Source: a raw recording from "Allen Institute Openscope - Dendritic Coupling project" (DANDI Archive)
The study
Awake head-fixed mice, free to run on a wheel, view Gabor-patch sequences and natural movies, first habitual and in later sessions with patterns violated. Apical dendrites and cell bodies are imaged together to test whether their coupling depends on how well visual input matches predictions.

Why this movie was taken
It is one of many sessions in that collection, not chosen for its content. Female mouse 621603 (Rbp4-Cre;Camk2a-tTA;Ai93, 172 days old), primary visual cortex. Two-photon GCaMP6f in layer 5 pyramidal neurons; brightening reports calcium rises. Left: nominal depth 25 µm, aimed at apical dendrites. Right: 355 µm, aimed at cell bodies. The planes are simultaneous (10.7 Hz), with separate fixed contrast (gamma 0.7); a bright cell can ghost at the same spot in the other panel. Gabor sequences run throughout (four 0.3 s images, then 0.3 s blank, every 1.5 s); surprise sequences at 7.9 to 13.6 s and 36.4 to 42.1 s. Recorded running speed is 0 cm/s throughout. The 160 frames cover 0 to 44.41 s, about 0.28 s apart, each averaging 3 raw frames, so single images are barely resolved. Motion-corrected and denoised by the authors; trimmed and shrunk. Scale not recorded; orientation may be rotated or mirrored.

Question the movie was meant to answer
Does calcium activity in each plane change over time, where, and does it relate to regular or surprise sequences or to activity in the other plane?

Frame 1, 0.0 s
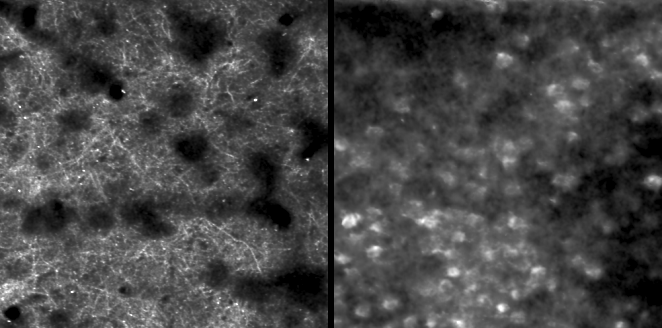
Layer 5 pyramidal neurons are filmed here at two levels of the same column of visual cortex: the thin tuft branches near the brain surface and, about 330 µm deeper, the cell bodies. In these neurons, feedforward input arrives largely on basal dendrites near the soma, while much feedback from higher areas lands on the tuft. In other work, back-propagating spikes and dendritic calcium spikes link the two compartments. Calcium entering during such events brightens GCaMP6f within tens to hundreds of milliseconds and fades more slowly. The experiment asks whether that coupling shifts when a Gabor sequence breaks the learned pattern.

At the start, the mouse is stationary and regular sequences are running. The superficial plane holds a dense mesh of fine processes, too interwoven to assign to parent cells; its bright puncta could be spines, axonal boutons or dendrites cut end-on. Unlabelled gaps, some elongated and branching, are probably blood vessels. In the deep plane, scattered somata stand out from hazy neuropil, some as rings because the indicator is largely excluded from the nucleus. A few somata are much brighter, but one frame cannot separate recent firing from high indicator expression, so this is only a baseline.

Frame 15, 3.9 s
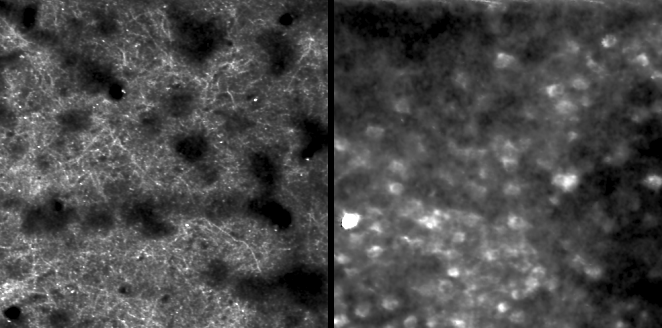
A few layer 5 neurons now fire strongly while most of their neighbours stay near baseline, so the response to the regular sequences is sparse. A soma right of centre flares at 3.1 s. Around 3.4 s, several separated somata brighten within a fraction of a second, one near the upper edge of the deep plane and fading by 3.9 s. From 3.6 to 3.9 s, a left-edge soma flares to saturation, most simply explained by a burst of spikes. That cell was moderately bright at 0.0 s and had dimmed by 2.0 s, so its early brightness was probably decaying calcium rather than high expression alone.

The tuft behaves differently. At 1.7 s, well-separated branches along the right margin and lower half of the superficial plane light up together, and all are nearly dark by 2.2 s. Only a small profile at the far left edge of the deep plane brightens with them, and modestly. In other V1 layer 5 neurons, tuft events usually span the whole tuft and almost all appear in the soma, whereas about 40% of somatic events fade before reaching the tuft (PMC6974354). The parent soma therefore probably lies outside the imaged plane, and the later somatic flares could lack a tuft counterpart for the same biological reason. A link to particular Gabors cannot be judged yet.

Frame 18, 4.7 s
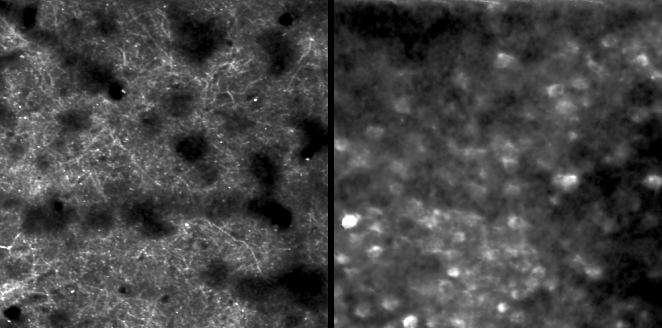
Activity is passing from one small set of layer 5 neurons to another. Several somata that were bright at 3.9 s, including one near the deep plane's upper corner and a central cluster, dim within about 0.5 s to near baseline, as expected when firing stops and calcium is cleared. The saturated left-edge soma stays very bright, consistent with slow decay after a strong burst, perhaps with some continued spiking. A different soma at the lower edge brightens from 4.5 s and is strongest at 4.7 s.

In the tuft, a short branched process at the left edge lights up at 4.5 s and is brightest at 4.7 s, while the surrounding mesh stays steady. Its rise and peak match the lower-edge soma's frame for frame, so that soma is its best partner by timing. The saturated soma lies closer beneath the branch, but flared about 0.9 s earlier, too early for the branch to be reporting a back-propagating spike from that first flare. The two matched signals could come from one neuron, or from different cells sharing an input; one coincidence cannot decide.

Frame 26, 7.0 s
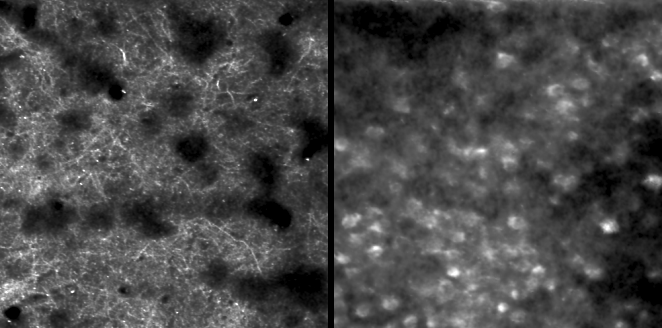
Calcium clears from the neurons that fired earlier, and a new set of tuft branches and deep cells becomes active. The saturated soma returns to near its neighbours' level by 5.6 s, about a second after it was last saturated, and the lower-edge soma and a central-right pair dim alongside it. This fits a finished burst followed by calcium removal. The branch at the left edge is already dark by 5.0 s, so its event was brief.

In the tuft, several short lower-left segments and one near the upper edge light up at 5.6 s and are almost gone by 5.9 s. Then several separate curved segments in the upper half brighten, two of them from 6.1 s, peaking at 6.4 to 6.7 s and fading by 7.0 s. Their near-synchrony suggests branches of one neuron, though shared input could also recruit different cells. In the deep plane, a soma and a thin process, probably a dendrite, flare by 6.7 s and remain bright at 7.0 s. Neither lies beneath those branches, and the tuft brightens first, so simple back-propagation from this soma is unlikely. All this precedes the surprise sequences.

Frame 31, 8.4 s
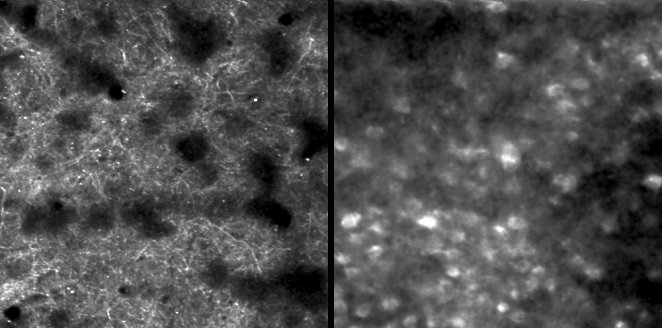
Several layer 5 neurons start firing together just after the surprise block begins. The soma and thin process active at 7.0 s lose about half their signal by 7.3 s, and the deep plane then stays fairly quiet until a lower-edge cell flares around 7.8 to 8.1 s. A central-left soma and a smaller cell to its right begin brightening at 8.1 s and are much stronger by 8.4 s, joined by a central soma and one near the left edge. The still-steepening rise suggests ongoing spike bursts, and the near-synchrony suggests shared input.

In the tuft, a thin left-edge branch lights up at 8.1 s and is brighter at 8.4 s. The rest of the mesh brightens slightly as a whole, together with the deep neuropil, as many weakly active processes driven by the same images would. The branch lies roughly above the left-edge soma, but their connection is unproven.

The timing does not establish a surprise response. In the published version of this task, the fourth image carries the violation (PMC10860604), which would fall near 8.8 s. The rise comes at the second image, so these cells are answering ordinary opening Gabors or ongoing activity.

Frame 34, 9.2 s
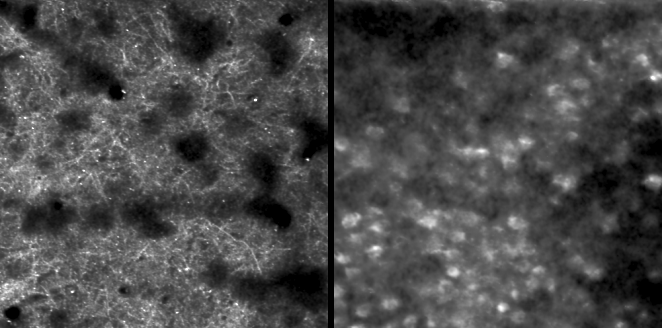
The layer 5 neurons that fired together at the start of this sequence now fall quiet, and a smaller, different set becomes active. The central-left, central and left-edge somata stop rising by 8.4 to 8.7 s and decline through 9.2 s, as expected when spiking slackens and calcium is pumped out. The small bright structure right of the central-left soma has lost more than half its signal by 8.9 s, when the central-left soma has lost only about a quarter. A smaller compartment can clear calcium faster, so it may be a dendrite rather than a cell body.

The left-edge tuft branch is dark by 8.7 s while the soma roughly below it is still bright. Its brief event neither proves nor excludes that soma as its parent.

Near the fourth image (about 8.8 to 9.1 s), a cell beside the fading central soma and one near the lower left corner brighten at 8.9 s; at 9.2 s an elongated process, probably a dendrite, and a right-edge cell flare. No clear tuft flare accompanies them. This timing would suit a response to the violation, but similar handovers occurred during regular sequences.

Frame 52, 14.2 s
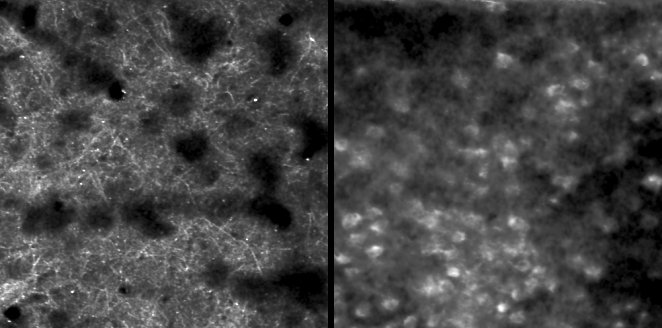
After one more round of activity the deep layer 5 population quietens, and then, as the surprise block ends, widely spaced tuft branches and a deep cluster fire together. Around 9.5 to 10.3 s, two left-edge or lower-left cells, the right-edge cell, a lower-centre cell and the lower-right soma seen at 7.0 s flare in quick succession. The elongated process stays bright through 11.5 s and fades by 12.6 s, too long for one spike's GCaMP6f decay, so it probably carried repeated spikes. The lower-right soma starts rising at about 10.1 s, during the third image, peaks at 10.3 s and is near baseline by 11.2 s. The violation did not trigger it, and it stays silent in the next two surprise sequences.

In the tuft, a short upper-left segment lights at 9.8 s, as it did at 5.6 s. The largest event comes at 13.7 s: branches at the upper right and lower left, with faint segments along the top, light together, while a lower-centre deep cluster flares; most have faded by 14.2 s. They begin rising at 13.4 s, during the last expected violation (about 13.3 to 13.6 s), so this is a candidate violation response. None of the other three surprise sequences in the block evoked one, and such distant branches may belong to more than one cell.

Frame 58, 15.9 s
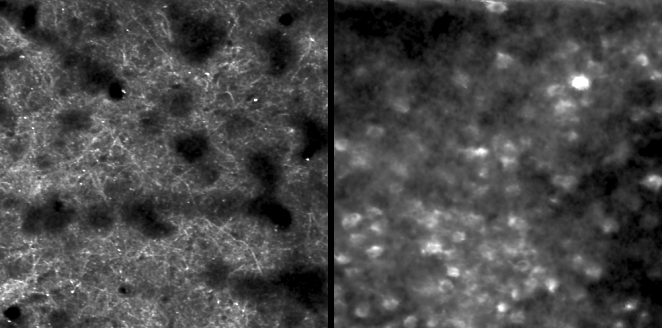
Layer 5 neurons become strongly active again during regular sequences, with a brief multi-branch tuft event among the deep flares. The lower-right soma brightens at 14.8 s, near the fourth image, and fades over the next half second. The central elongated process flares at 15.1 s and stays elevated through 15.9 s. It appears to be the one that lit up at 9.2 s; this repeat near a regular fourth image (about 14.8 to 15.1 s) weakens a violation-specific reading.

In the tuft, two segments begin brightening at 15.1 s; by 15.4 s several separate left-hand and central branches are lit, and most are dim by 15.6 s. Their synchrony suggests one neuron's arbor or shared input. The deep process is a possible partner by timing, but continuity is unproven and its signal lasts longer.

As these branches fade, an upper-right soma brightens at 15.6 s and saturates by 15.9 s, probably from a spike burst, and two lower-right cells flare with it. A second, fainter tuft set lights at the same moment: a beaded branch and short segments near the position above the upper-right soma, and a forked segment at the lower left. The first tuft event came too early for this burst, but back-propagation could explain part of the second; shared input could too.

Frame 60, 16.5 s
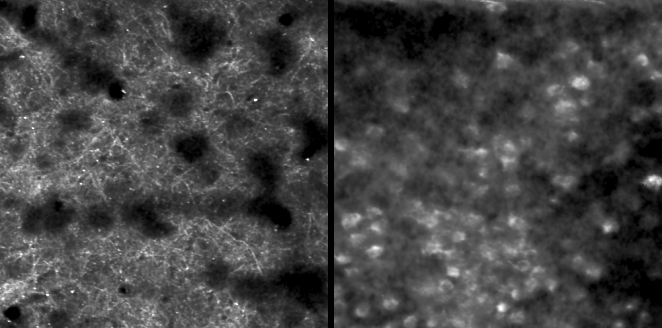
The layer 5 neurons that fired around 15.9 s are now mostly recovering, although the regular Gabors are still running. The upper-right soma starts dimming at 16.2 s and its outline is clear again by 16.5 s, though it remains brighter than most neighbours. That fits a short spike burst followed by calcium buffering and extrusion; because its peak saturated, the true decay rate cannot be read. The central elongated process dims in parallel, and two lower-right cells are already much dimmer by 16.2 s. A lower-left soma holds its signal until 16.2 s and then drops, so firing did not stop everywhere at once.

A right-edge cell flares at 16.2 s and is already declining at 16.5 s, when the lower-right soma brightens weakly, again near the regular fourth image.

In the tuft, the beaded branch and upper-centre segments that lit as the upper-right soma burst are dim again by 16.2 s. They faded faster than the soma, as thin branches can, so the pair remains a candidate for spikes invading the tuft. A single coincidence cannot show it, and no wider arbor lights up.

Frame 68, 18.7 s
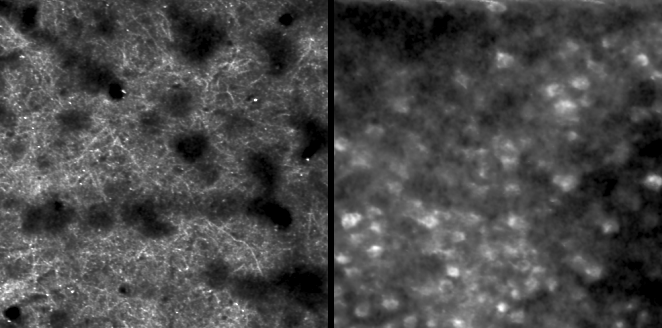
The layer 5 population keeps firing sparsely through regular sequences, with individual cells active at different moments. The upper-right soma keeps dimming through 18.4 s, a longer recovery than the lower-right soma's, which may mean a larger burst or some continued spiking. The central elongated process rebrightens at 17.3 s and fades over the next second. That is near the second Gabor, whereas its flares at 9.2 and 15.1 s came near the fourth, so it shows no fixed preference for one image.

The lower-right soma, weakly bright at 16.5 s, dims, then flares more strongly at 17.9 s and is near baseline by 18.4 s, fitting a short burst. Counting its peaks at 10.3 and 14.8 s, it has now flared four times near a fourth image, in surprise and regular sequences alike, against one earlier flare at 7.0 s near the third. That points to a late-sequence preference, though many sequences evoke nothing. At 18.7 s, early in a new sequence, several somata on both sides of the deep plane brighten modestly together, which could reflect shared visual input.

The tuft shows no clear branch event, so these somatic signals again lack a visible partner.

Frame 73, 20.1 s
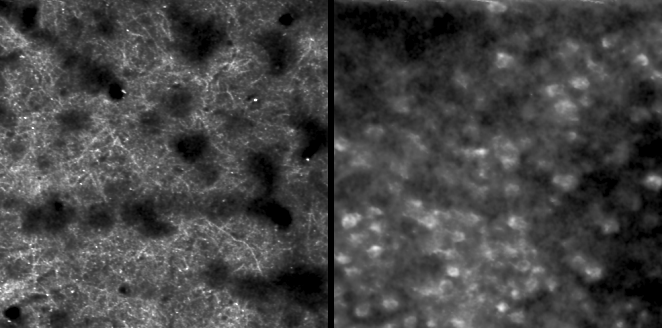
A few layer 5 neurons turn the modest shared brightening of 18.7 s into strong, brief bursts, and the population then quiets within the same regular sequence. The left-edge soma and one at the lower edge saturate by 19.0 s, and a smaller soma just above the left-edge cell and the central-left soma brighten with them. The smaller cell fades first. The two saturated somata are still very bright at 19.3 s, dim by 19.6 s and are near their starting level by 19.8 s, so their bursts had probably ended by about the fourth image. Most of this group also rose together around 3.6 to 4.2 s, and the left-edge and central-left cells again at 8.1 to 8.4 s, each time early in a sequence. That recurrence near the second Gabor, in regular and surprise sequences, suggests a shared visual drive to a small group, which skips many sequences.

At 20.1 s, as the next sequence opens, a short central process starts brightening, probably the elongated one that flared earlier; it is still rising, so its phase cannot yet be judged.

The tuft shows no branch event, even during the saturating bursts, so strong somatic firing again has no visible partner in this superficial field.

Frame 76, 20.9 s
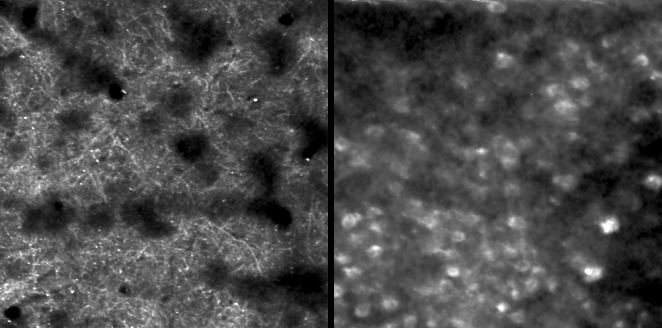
Calcium activity passes within one regular sequence from the central elongated process to two layer 5 neurons at the lower right. The process peaks at 20.4 s, near the second Gabor, and declines through 20.9 s, so calcium clearance is probably overtaking influx.

The upper of the two somata is strongly bright by 20.7 s and saturated at 20.9 s. The lower one changes little until it flares at 20.9 s, so their bursts probably began at different times. The upper soma is the cell that flared at 10.3, 14.8, 16.5 and 17.9 s. A fifth peak near the fourth image strengthens its late-sequence preference. This rise begins around the third image, so delayed drive from that Gabor is as good an explanation as the fourth. It skipped the sequence in between, so its responses are selective in phase but not reliable.

In the tuft, a short upper-left segment brightens at 20.4 s, as the deep process peaks, and is dim by 20.7 s. The same segment lit at 5.6 and 9.8 s; the process was active at 9.8 s but quiet at 5.6 s, so the pairing is inconsistent. No broader tuft event accompanies the later somatic bursts.

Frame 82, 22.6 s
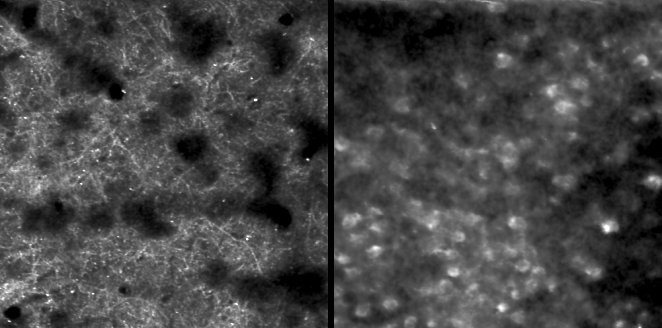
The upper of the two lower-right layer 5 neurons fires again, while its partner recovers. Both somata dim from 21.2 s as their bursts end and calcium is cleared. The upper one falls to a low by about 21.8 to 22.1 s, then rebrightens at 22.3 s and holds through 22.6 s; the lower one keeps fading, so they do not simply share one input.

The rebound again falls near a regular fourth image (about 22.3 s). With the 16.5, 17.9 and 20.9 s events, this strengthens the case for a late-sequence preference. The cell still misses some cycles, and delayed drive from the third image could also explain it.

Elsewhere, two lower-left cells begin rising at 20.9 s, during the previous fourth image, peak at 21.2 s and return to near baseline by about 22.1 s. The central process stays near baseline.

In the tuft, a few puncta by a lower-right branch brighten at 22.3 s and persist, probably spines or boutons. No whole branch follows, so the matching onset does not show coupling.

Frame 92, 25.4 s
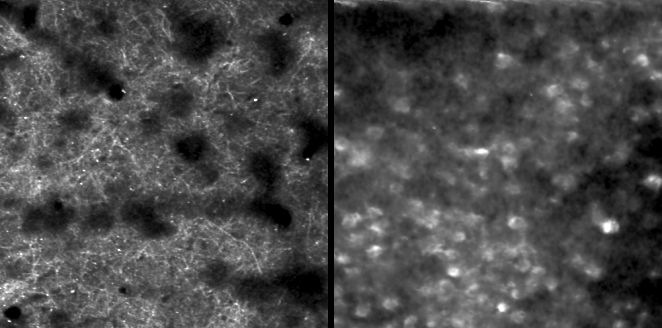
One lower-right layer 5 neuron now fires in step with the regular sequences. The upper soma of the pair dims by 23.2 to 23.5 s, flares at 24.0 s, dims by 24.6 s and is bright again at 25.4 s. Each peak falls near a regular fourth image (about 23.8 and 25.3 s). With 20.9 and 22.3 s, that makes four consecutive sequences. The cell probably receives drive tied to the third or fourth Gabor, and no violation is needed.

The central elongated process brightens twice, at 23.7 s and more strongly at 24.9 s, with a partial dip at 24.3 s, and stays bright at its right end to 25.4 s. Its stronger rise comes near the second Gabor and outlasts it, suggesting repeated or sustained calcium entry. A small spot to its upper left flares from 22.9 to 23.7 s and is almost gone by 24.3 s, perhaps a dendrite crossing the plane. A left-edge cell flares at 24.6 to 24.9 s, as a sequence opens, and fades by 25.4 s.

The tuft shows no branch event, and its puncta from 22.6 s have dimmed, so this rhythmic somatic firing has no visible tuft partner.

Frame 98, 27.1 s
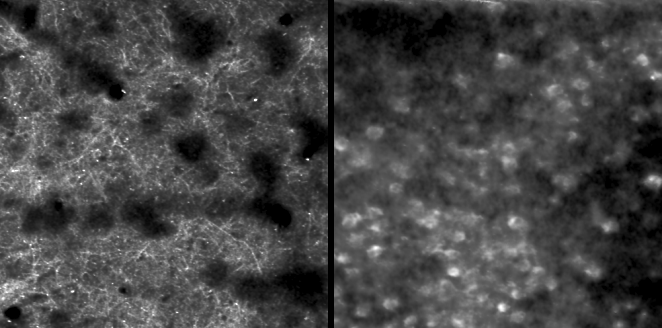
A layer 5 neuron fires a brief burst just as several tuft branches light up, a close tuft-soma match in time. At 26.3 s, near the second Gabor, a forked branch and a short segment at the lower left, with fainter segments further up, flare in the tuft and fade over the next frame or two. A ring-shaped soma beneath this general area begins rising at 26.3 s, peaks at 26.5 s and is almost at baseline by 27.1 s. One spiking neuron could produce both signals, with calcium clearing faster from thin branches. Against this, the same soma flared at 3.9 and 19.0 s without these branches, although weaker somatic events can fail to reach the tuft. At 0.28 s per frame, I cannot tell a back-propagating spike from a tuft event driving the soma. A nearby central-left soma also peaks at 26.5 s; both belong to the left-hand group that rose near the second Gabor at 19.0 s, so shared visual input to different cells remains a strong alternative.

The rhythmic lower-right soma dims by 26.0 s and does not flare near the fourth image (about 26.8 s), so its run of four ends without any violation. The central process also fades, its calcium entry apparently over.

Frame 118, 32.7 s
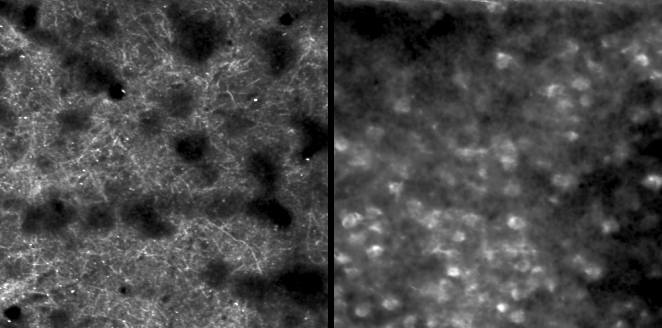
Layer 5 activity stays sparse and partly tied to the sequences, with two brief tuft events each accompanied by deep flares. The rhythmic lower-right soma resumes: it saturates at 28.2 to 28.5 s and flares more weakly at 31.3 s, both near a regular fourth image, skipping the sequence between. The right end of the central process saturates at 27.9 s, is near baseline at 29.0 s, and brightens again from 30.7 to 31.6 s. Both rises start near a second Gabor, as those at 17.3, 20.4 and 24.9 s peaked, so since about 17 s its responses lean toward that image, though many sequences evoke none.

In the tuft, a lower-edge branch is lit at 27.9 s. At 28.8 s a long oblique branch, a curled lower-left segment and others near the top light together, gone by 29.9 s. These are different branches from those at 26.3 s. An upper-right and a lower-edge soma peak with them at 28.8 s, so possible partners exist, but neither is traced to them.

At 31.3 s a curved lower-left branch lights as a lower, left-of-centre soma begins rising; the branch fades by 31.8 s, while the soma peaks at 31.6 s and decays more slowly. A central-left cluster brightens modestly at 30.7 s, and a left-hand soma at 32.7 s.

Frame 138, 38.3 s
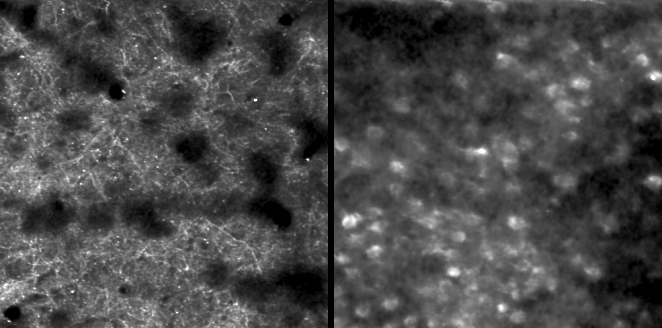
Layer 5 activity remains sparse and keeps changing hands, and the second surprise block brings no population-wide somatic surge, though its first sequence carries a large tuft event. Before the block, the rhythmic lower-right soma flares at 34.4 s, during a regular fourth image. At 35.2 to 35.5 s a soma right of centre brightens strongly while upper tuft branches light, including the upper-right ones active at 13.7 s; at 35.8 to 36.0 s a separate lower-centre set follows, and the lower-left branches from 13.7 s relight faintly. Those two groups now fire apart, so the 13.7 s event probably involved more than one arbor.

At 36.9 to 37.1 s the left-edge and central-left somata rise near the second Gabor, before any violation. From 37.4 to 38.0 s, branches in the upper left and along the lower edge light together, peaking at 37.7 s, as a diffuse deep profile and a left-hand soma brighten. This begins during the expected violation (about 37.3 to 37.6 s), so it suits a violation response, but comparable tuft events occurred in regular sequences. The rhythmic cell stays quiet.

The central process brightens at 35.2 to 35.5 and 38.3 s, near the second Gabor in a regular and then a surprise sequence, strengthening its lean toward that image whichever block is running.

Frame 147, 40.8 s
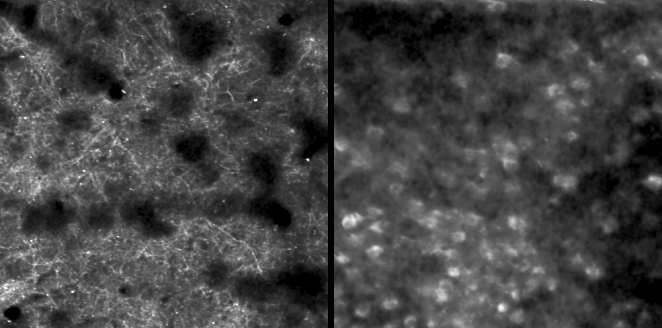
A few layer 5 neurons fire in succession during the surprise block, and two short tuft events accompany particular bursts. The rhythmic lower-right soma begins brightening at 38.5 s, saturates at 38.8 to 39.1 s and is much dimmer by 39.7 s. Its peak falls near the expected violation, but its rise starts before that image (about 38.8 s), so the violation cannot have triggered it; its usual late-sequence drive suffices.

At 38.8 to 39.1 s, two separate tuft segments light up, dark by 39.7 s. One also lit with this soma's flare at 34.4 s, but not with many of its other flares, so spikes may reach it only sometimes, or the match is chance.

At 40.2 to 40.5 s, a right-of-centre soma and the left-edge soma are bright, and a lower, left-of-centre soma jumps at 40.5 s. That last rise overlaps the expected violation (about 40.3 s), yet the same cell flared near a regular fourth image at 31.3 to 31.6 s. Part of the lower-left tuft branch that lit with it then lights with it again, the only repeated pairing of this kind for that cell. Repetition makes coupling more plausible, without tracing it.

The central process rebrightens at 39.1 s and is near baseline by 40.2 s, so its lean toward the second Gabor is not exclusive. Most neighbours hardly join, giving no sign of a population surprise response.

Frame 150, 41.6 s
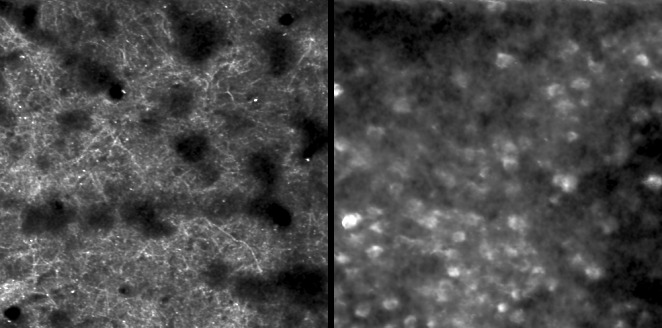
A few layer 5 neurons fire in succession as the last surprise sequence opens, before its unexpected image could have arrived. A soma cut by the left border of the deep plane jumps from near baseline by 41.1 s, close to the first Gabor, peaks around 41.3 s and is still bright at 41.6 s. That fast rise and slower fall fit a brief spike burst; the same cell flared at the opening of a regular sequence at 24.6 to 24.9 s. A right-of-centre soma dips at 41.1 s and is bright again at 41.6 s, so its firing probably resumed. The left-edge soma of the early-responding group starts rising at 41.3 s, near the second Gabor, and saturates at 41.6 s as its ring fills in.

All three onsets precede the expected violation (about 41.8 s), so that image cannot have caused them; ordinary image drive or ongoing activity are better candidates.

The tuft mesh shows no branch event, even with the saturating burst. The border cell's dendrites may lie outside this field, and weak invasion of the others could go undetected.

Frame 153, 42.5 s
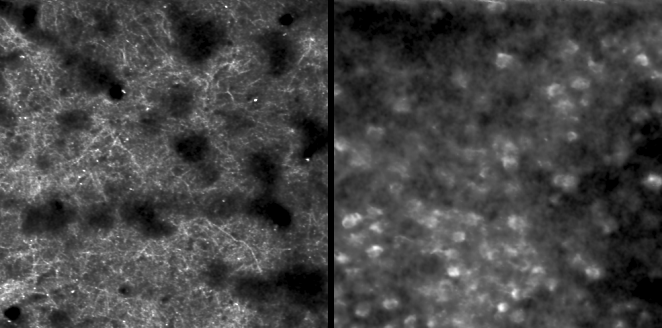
The layer 5 neurons that fired early in the last surprise sequence now recover together, and no strong new cells replace them. The left-edge soma loses saturation by 41.9 s, and most of its fall is over by 42.2 s. Its nucleus-excluding ring is visible again, beside a smaller profile that is probably a touching cell. The fast fall fits a short burst that had ended by about 41.6 s, followed by calcium buffering and extrusion. The border cell fades more gradually and has lost about three quarters of its signal by 42.5 s, while the right-of-centre soma dims mainly between 41.6 and 42.2 s.

The expected violation (about 41.8 to 42.1 s) thus falls during this decline. One small left-hand cell peaks modestly at 41.9 s, but it was already rising at 41.6 s, and neither plane shows a strong new flare at 41.9 or 42.2 s. The tuft mesh shows no branch event. This argues against a strong, reliable violation response in this field, although isolated spikes or weak dendritic signals could be missed. By 42.5 s regular sequences have resumed, without a visible rebound.

